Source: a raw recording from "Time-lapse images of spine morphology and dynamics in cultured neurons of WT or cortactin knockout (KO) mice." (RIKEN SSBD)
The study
Cultured neurons from wild-type and cortactin-knockout mice are compared by confocal imaging. Cortactin is an F-actin- and Arp2/3-binding protein concentrated in dendritic spines. One experiment follows spine shape over 80 min; another follows GFP-actin turnover in single spines after photobleaching.

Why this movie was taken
It is one wild-type recording from the spine-shape experiment, collected for comparison with knockout recordings. It shows dendrites and spines of living hippocampal CA1 pyramidal neurons in culture (slice culture is inferred; culture age unknown). Grey is green fluorescence (EGFP channel), inferred to be a cell fill showing shape; the construct is not recorded. Single panel, 60x water objective, 5 frames at 0, 20, 41, 60 and 80 min; no stimulus or drug is recorded. Field about 51 by 52 µm, 0.0515 µm per pixel after 2x enlargement. Each frame is a maximum projection of 25 to 27 planes 0.5 µm apart, so depth is lost, and processes near the stack edges can fade or appear because the depth covered differs. Planes were lightly smoothed, and frames aligned and cropped. Contrast is fixed (gamma 0.65), with the brightest pixels clipped and no bleaching correction.

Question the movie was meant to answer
How do the number, shape and position of spines on wild-type dendrites compare from frame to frame over 80 min without a recorded stimulus?

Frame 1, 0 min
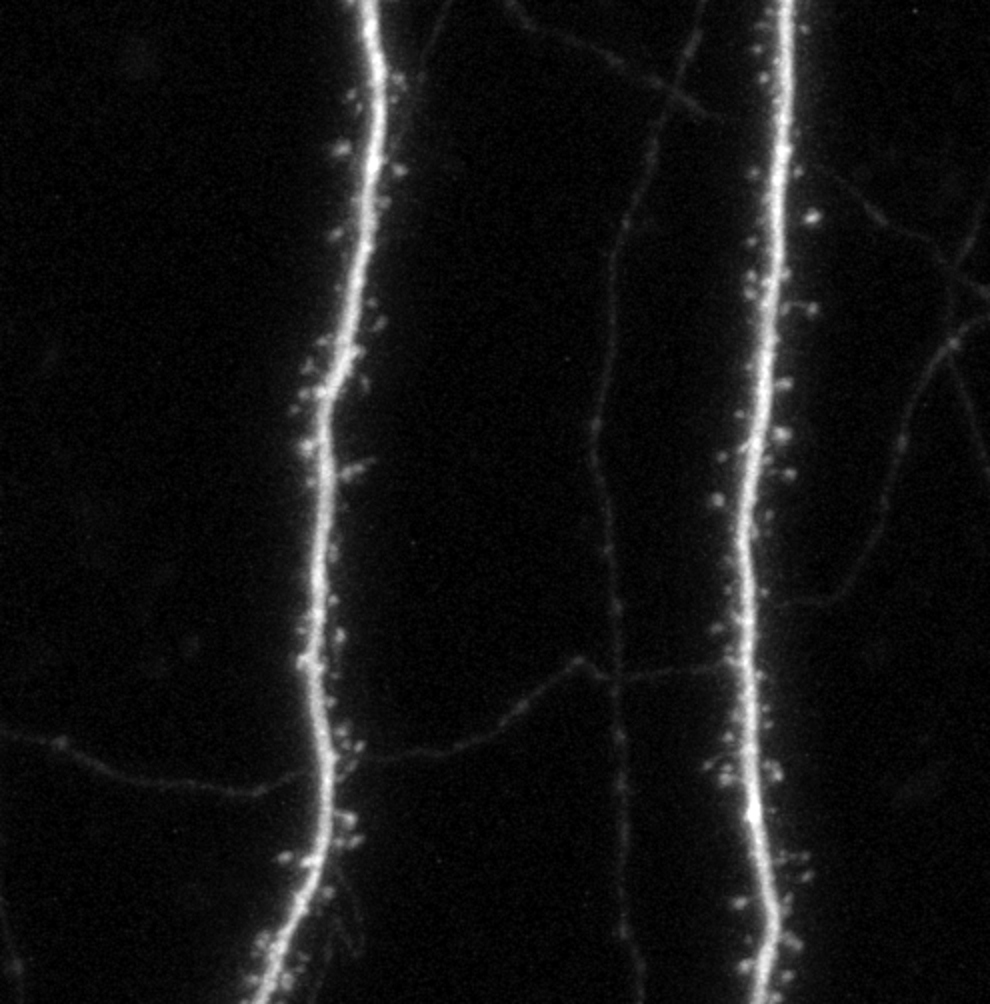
Two dendrites of CA1 pyramidal neurons run side by side here, studded with spines, the small protrusions that receive most of their excitatory synapses. In each spine a narrow neck partly isolates the head's calcium and signalling molecules from the shaft. Its shape rests on actin: in other work, Arp2/3 nucleates branched filaments that push the head membrane outward, cortactin stabilises those branches [PMC11102864], and spine actin turns over in two pools, a dynamic one within about a minute and a more stable one over some 17 minutes [PMC4122166], so a spine can persist while its outline keeps changing. This wild-type recording asks how much spines change without a recorded stimulus, as a baseline for neurons lacking cortactin.

At the start the dendrites look healthy and mature: their shafts are smooth and continuous, without the beading of injured dendrites, and spines are dense. Many spines carry round heads, some well clear of the shaft on faint necks; others are stubby, and one longer, irregular protrusion could be a filopodium or overlapping spines. The presumed fill reports volume, not actin, so brighter heads are probably larger. Spines above or below the shaft are hidden in the projection. Thin processes with periodic swellings, probably axons with boutons, cross the field, but crossing a dendrite does not prove a synapse.

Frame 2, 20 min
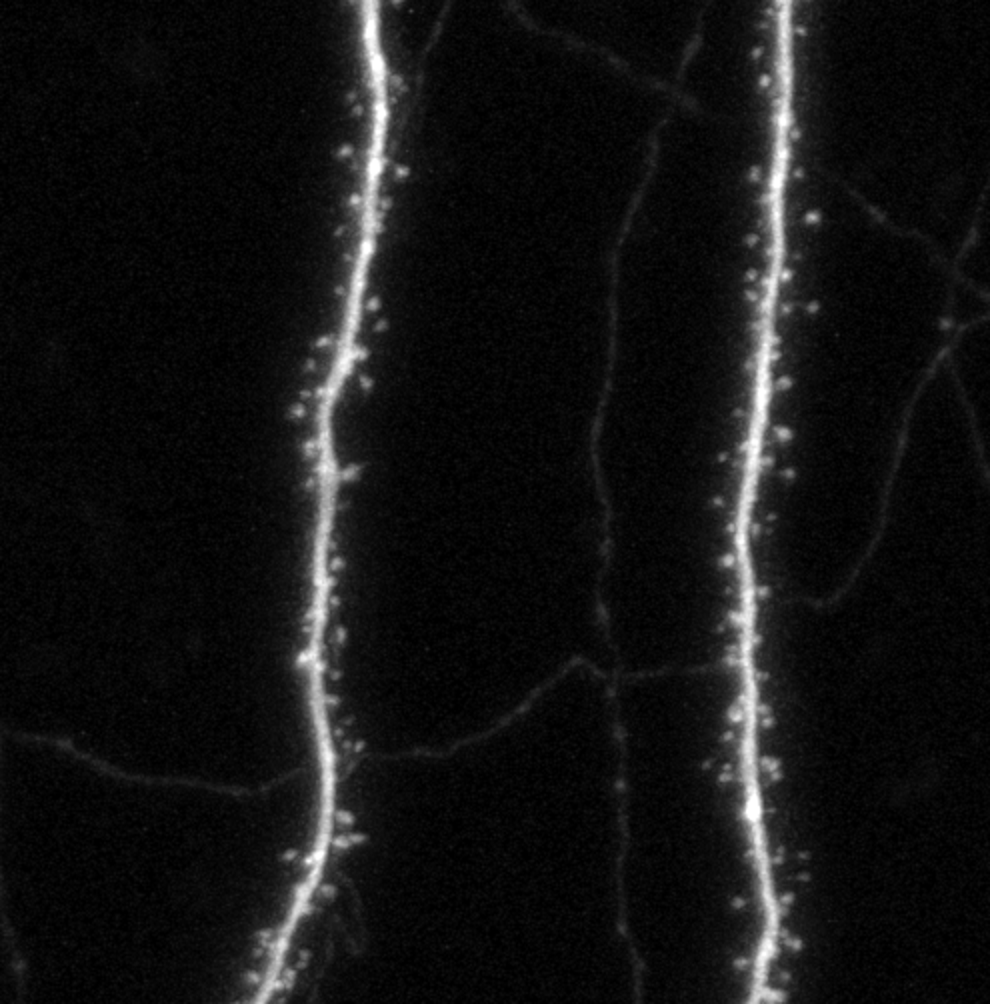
Over these 20 minutes the two dendrites keep most of their spines while individual heads are remodelled, as expected if the synaptic sites are stable but the actin inside them keeps turning over. Most heads can be matched at the same points along the shafts. Changes run both ways, with gains about twice as common as losses: on the right dendrite one well-separated head has dimmed and probably shrunk, while a little further down a barely visible spine now has a distinct head. Several heads near the bend of the left dendrite are also brighter and rounder. Opposite changes so close together argue against bleaching or a uniform focus shift, and suggest that each spine sets its own balance of actin assembly and loss, though tilting or small depth shifts could contribute.

The irregular protrusion has shortened by about 0.5 µm, leaving only a faint tip on its broad base, perhaps a filopodium-like extension withdrawing from a spine head. Along the presumed axon between the dendrites, one swelling has faded, and the stretch just above the crossing with another process has swung sideways by about 0.8 µm while the stretch below it stays nearly in place, so this axon and perhaps its varicosities are mobile too.

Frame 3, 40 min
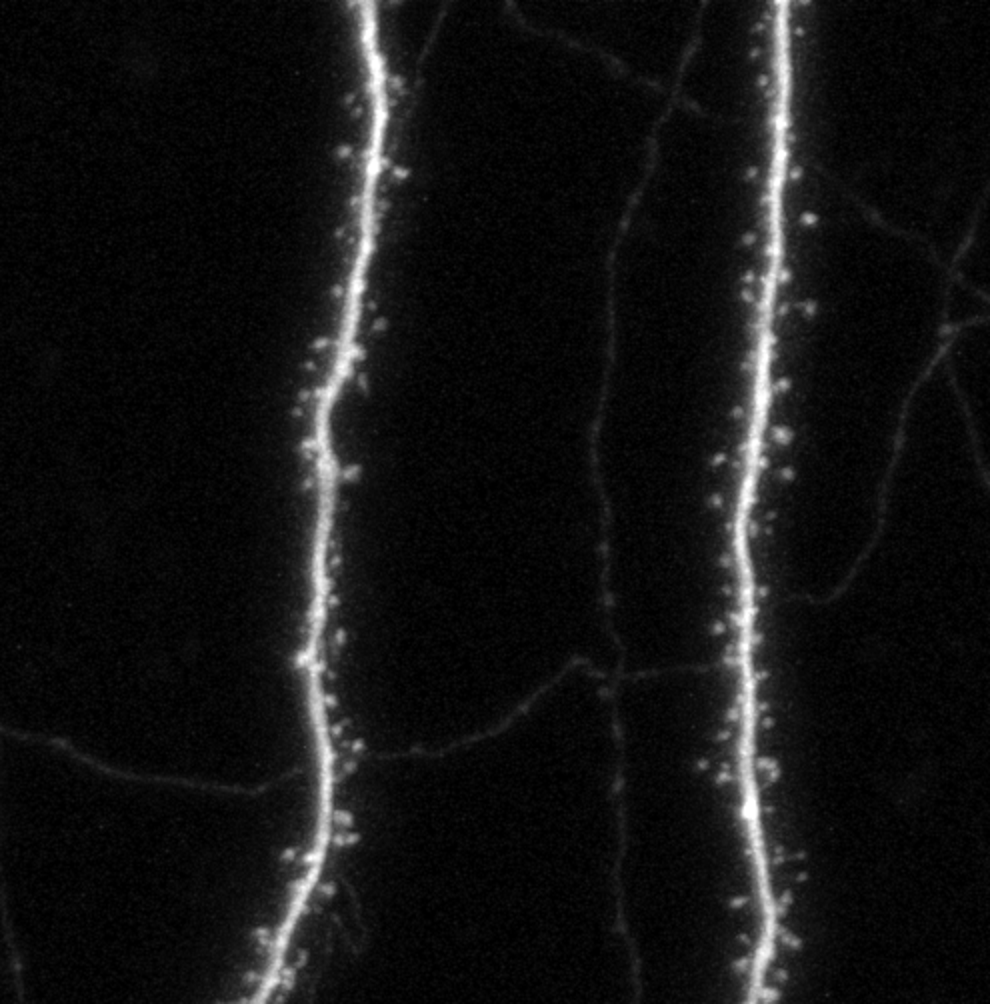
The dendrites keep nearly all their spine sites but redistribute volume among the heads, and some recent gains do not last. At the bend of the left dendrite, an outer head that was bright at 20 min has dimmed, and further up one of two neighbouring heads has nearly faded while its partner persists. On the right dendrite, the head that had become distinct by 20 min has lost more than half its contrast but is still there, several other heads along the middle stretch have become more distinct, and a cluster lower down has dimmed. Such mixed changes fit local, fluctuating actin assembly rather than a dendrite-wide growth signal, although a slight tilt could hide or expose some heads. A faded head may have shrunk or turned beneath the shaft, so it is not yet a lost spine.

The irregular protrusion on the left dendrite has lost its remaining tip and become a compact head, which supports withdrawal of an extension from a persisting spine. In other work, branched actin supports such broad heads; this fill cannot show cortactin's part in it.

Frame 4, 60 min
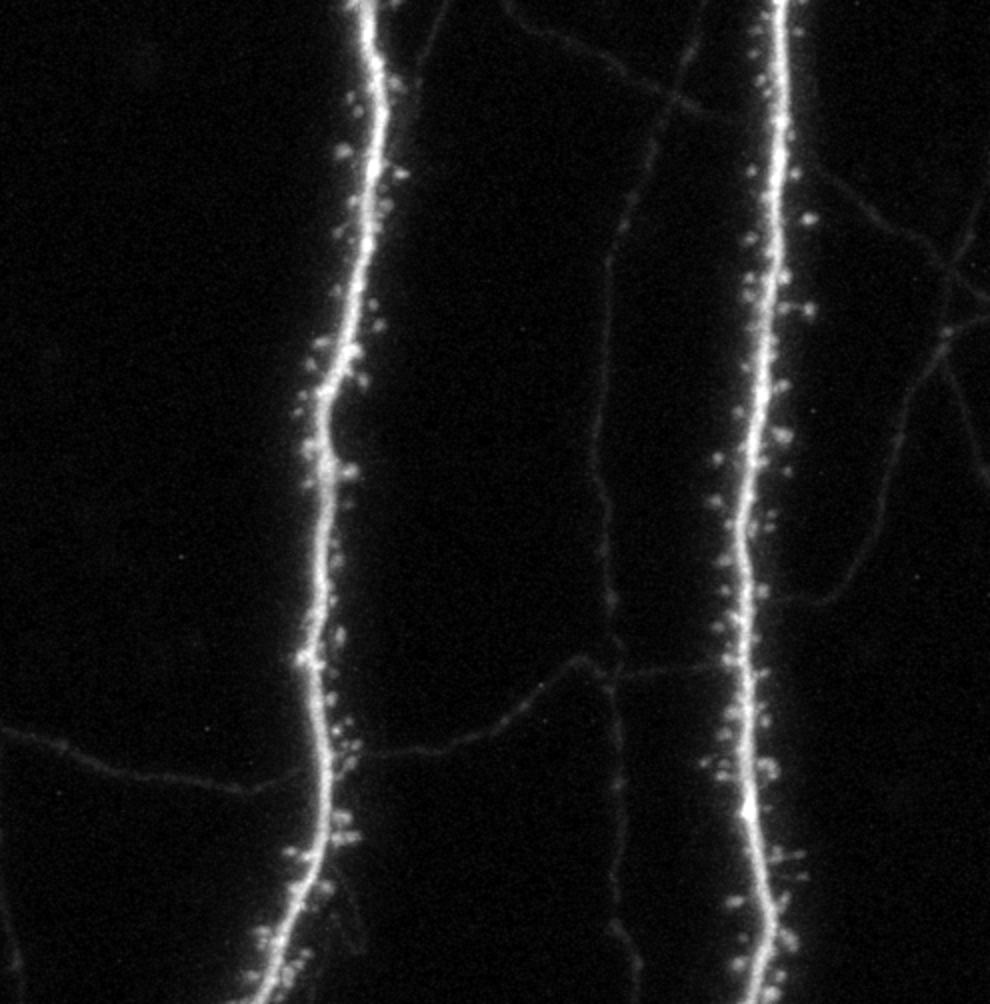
Both dendrites still hold nearly all their spine sites after an hour, while the heads go on changing shape independently. Just above the bend of the left dendrite, a spine that was elongated at 40 min now ends in a compact, rounded head, and a small neighbour further up is clearer. On the right dendrite, one outer head in the middle stretch has shrunk or dimmed, although the larger head just above it persists. Such local differences fit spine-by-spine actin remodelling, probably shifting between extension and head broadening, though rotation could also make an elongated head look round.

Two outlying heads on the right dendrite now show clearer links to the shaft. These are more likely existing necks coming into better view than new growth, since the heads were already present. Between the dendrites, the presumed axon has bent sideways along its lower stretch while a varicosity above stays put, so parts of it seem free to move.

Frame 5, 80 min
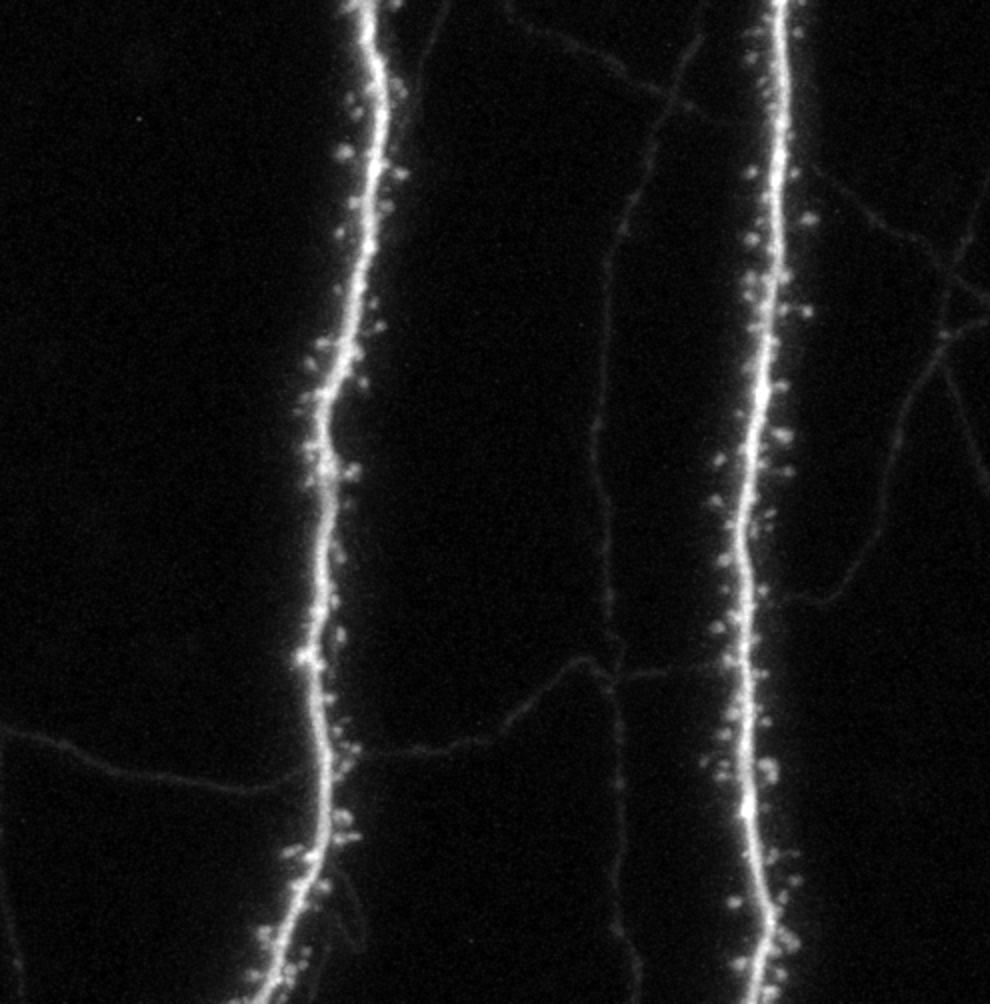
Over the last 20 minutes both dendrites keep most of their recognisable spine sites, and the heads fluctuate around those sites with no overall growth or loss. The clearest change is high on the right dendrite, where the brightest outlying head has lost about a third of its peak signal and looks flatter, while a head about 1 µm further along on the opposite flank has brightened. The spines have probably shifted volume independently, though a tilt lifting one flank and lowering the other could do the same. In the middle stretch of that dendrite, the outer head that had dimmed by 60 min is slightly clearer again, with the larger head above it steady, so that spine had not been eliminated. Lower down, one broad, arched head looks fuller, whereas an outlying head further toward the bottom, on a long thin neck, has faded. At the left dendrite's bend, the outer head has also dimmed.

The presumed axons largely hold their course. Several of their varicosities are fainter while others are unchanged, and the shafts are no dimmer, so a depth difference is likelier than bleaching or bouton loss.

This wild-type baseline is thus persistent sites with restless heads; cortactin's contribution needs the knockout comparison.

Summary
Spines on these CA1 dendrites keep their places while their heads keep changing, probably because lasting synaptic contacts are built on actin that turns over quickly. The fill shows shape, not actin or synapses. At 0 min both dendrites are smooth and densely spined, and they stay so to 80 min. From 0 to 20 min one separated head on the right dendrite dims while a barely visible one nearby becomes distinct; that head dims again by 40 min but persists. An irregular protrusion on the left dendrite shortens by about 0.5 µm by 20 min and is compact from 40 min onward. Some gains reverse: two heads on the left dendrite that brightened by 20 min are faint again at 40 min. Just above the bend, a spine round at 20 min is elongated at 40 min and round again at 60 min. On the right dendrite, a head that dims at 60 min is still present at 80 min, and the brightest outlying head higher up loses about a third of its peak signal in the last 20 minutes. These opposite, reversible changes suggest spine-by-spine remodelling. Gains outnumber losses until 60 min, then no longer do, while the shafts change by only a few percent; this could be slight net head growth or sharper focus, and there is no sign of collapse.

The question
The movie answers the question partly. Positions are clearest: most recognisable spines occupy the same points along both shafts in all five frames. Shape varies most, shown by the protrusion becoming compact between 0 and 40 min and the spine elongating and rounding again between 20 and 60 min. Number is roughly stable: an automated count of heads beside the two shafts gives 88 to 97 per frame with no trend, and about two thirds of all sites detected at any time are found in all five frames. Most of the rest are probably faint heads crossing the detection limit, since such heads can dim and return, as on the right dendrite from 0 to 40 min, so disappearance in one frame does not prove elimination. Projection, tilt, hidden spines and 20-minute gaps limit the comparison. Cortactin's role cannot be judged without knockout recordings.

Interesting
First, a large spine on the lower right dendrite forms an arch that is open toward the shaft, already present at 0 min. Its lower lobe is the brighter at first, but by 20 min the upper lobe has filled out. A thin strand runs from the lower lobe back to the shaft, best seen at 40 and 60 min, which makes the arch look like a ring. It could be two touching heads, the lower one on its own neck, or one strongly curved head. Confidence is low to moderate; super-resolution imaging or correlated electron microscopy would distinguish them.

Second, the presumed axon between the dendrites shifts sideways by roughly 0.8 µm just above its crossing by 20 min, then partly returns, while the crossing process holds its course. Perhaps this stretch is weakly anchored. The shift is fairly certain, its cause is not; faster imaging with presynaptic and adhesion markers would test it.

Third, one outlying, long-necked head low on the right dendrite sits about 0.25 µm closer to the shaft at 80 min, while its neighbour fades. The neck may have shortened or swung. Confidence is low; volumetric imaging every minute, with actin and PSD-95 labels, could separate these.

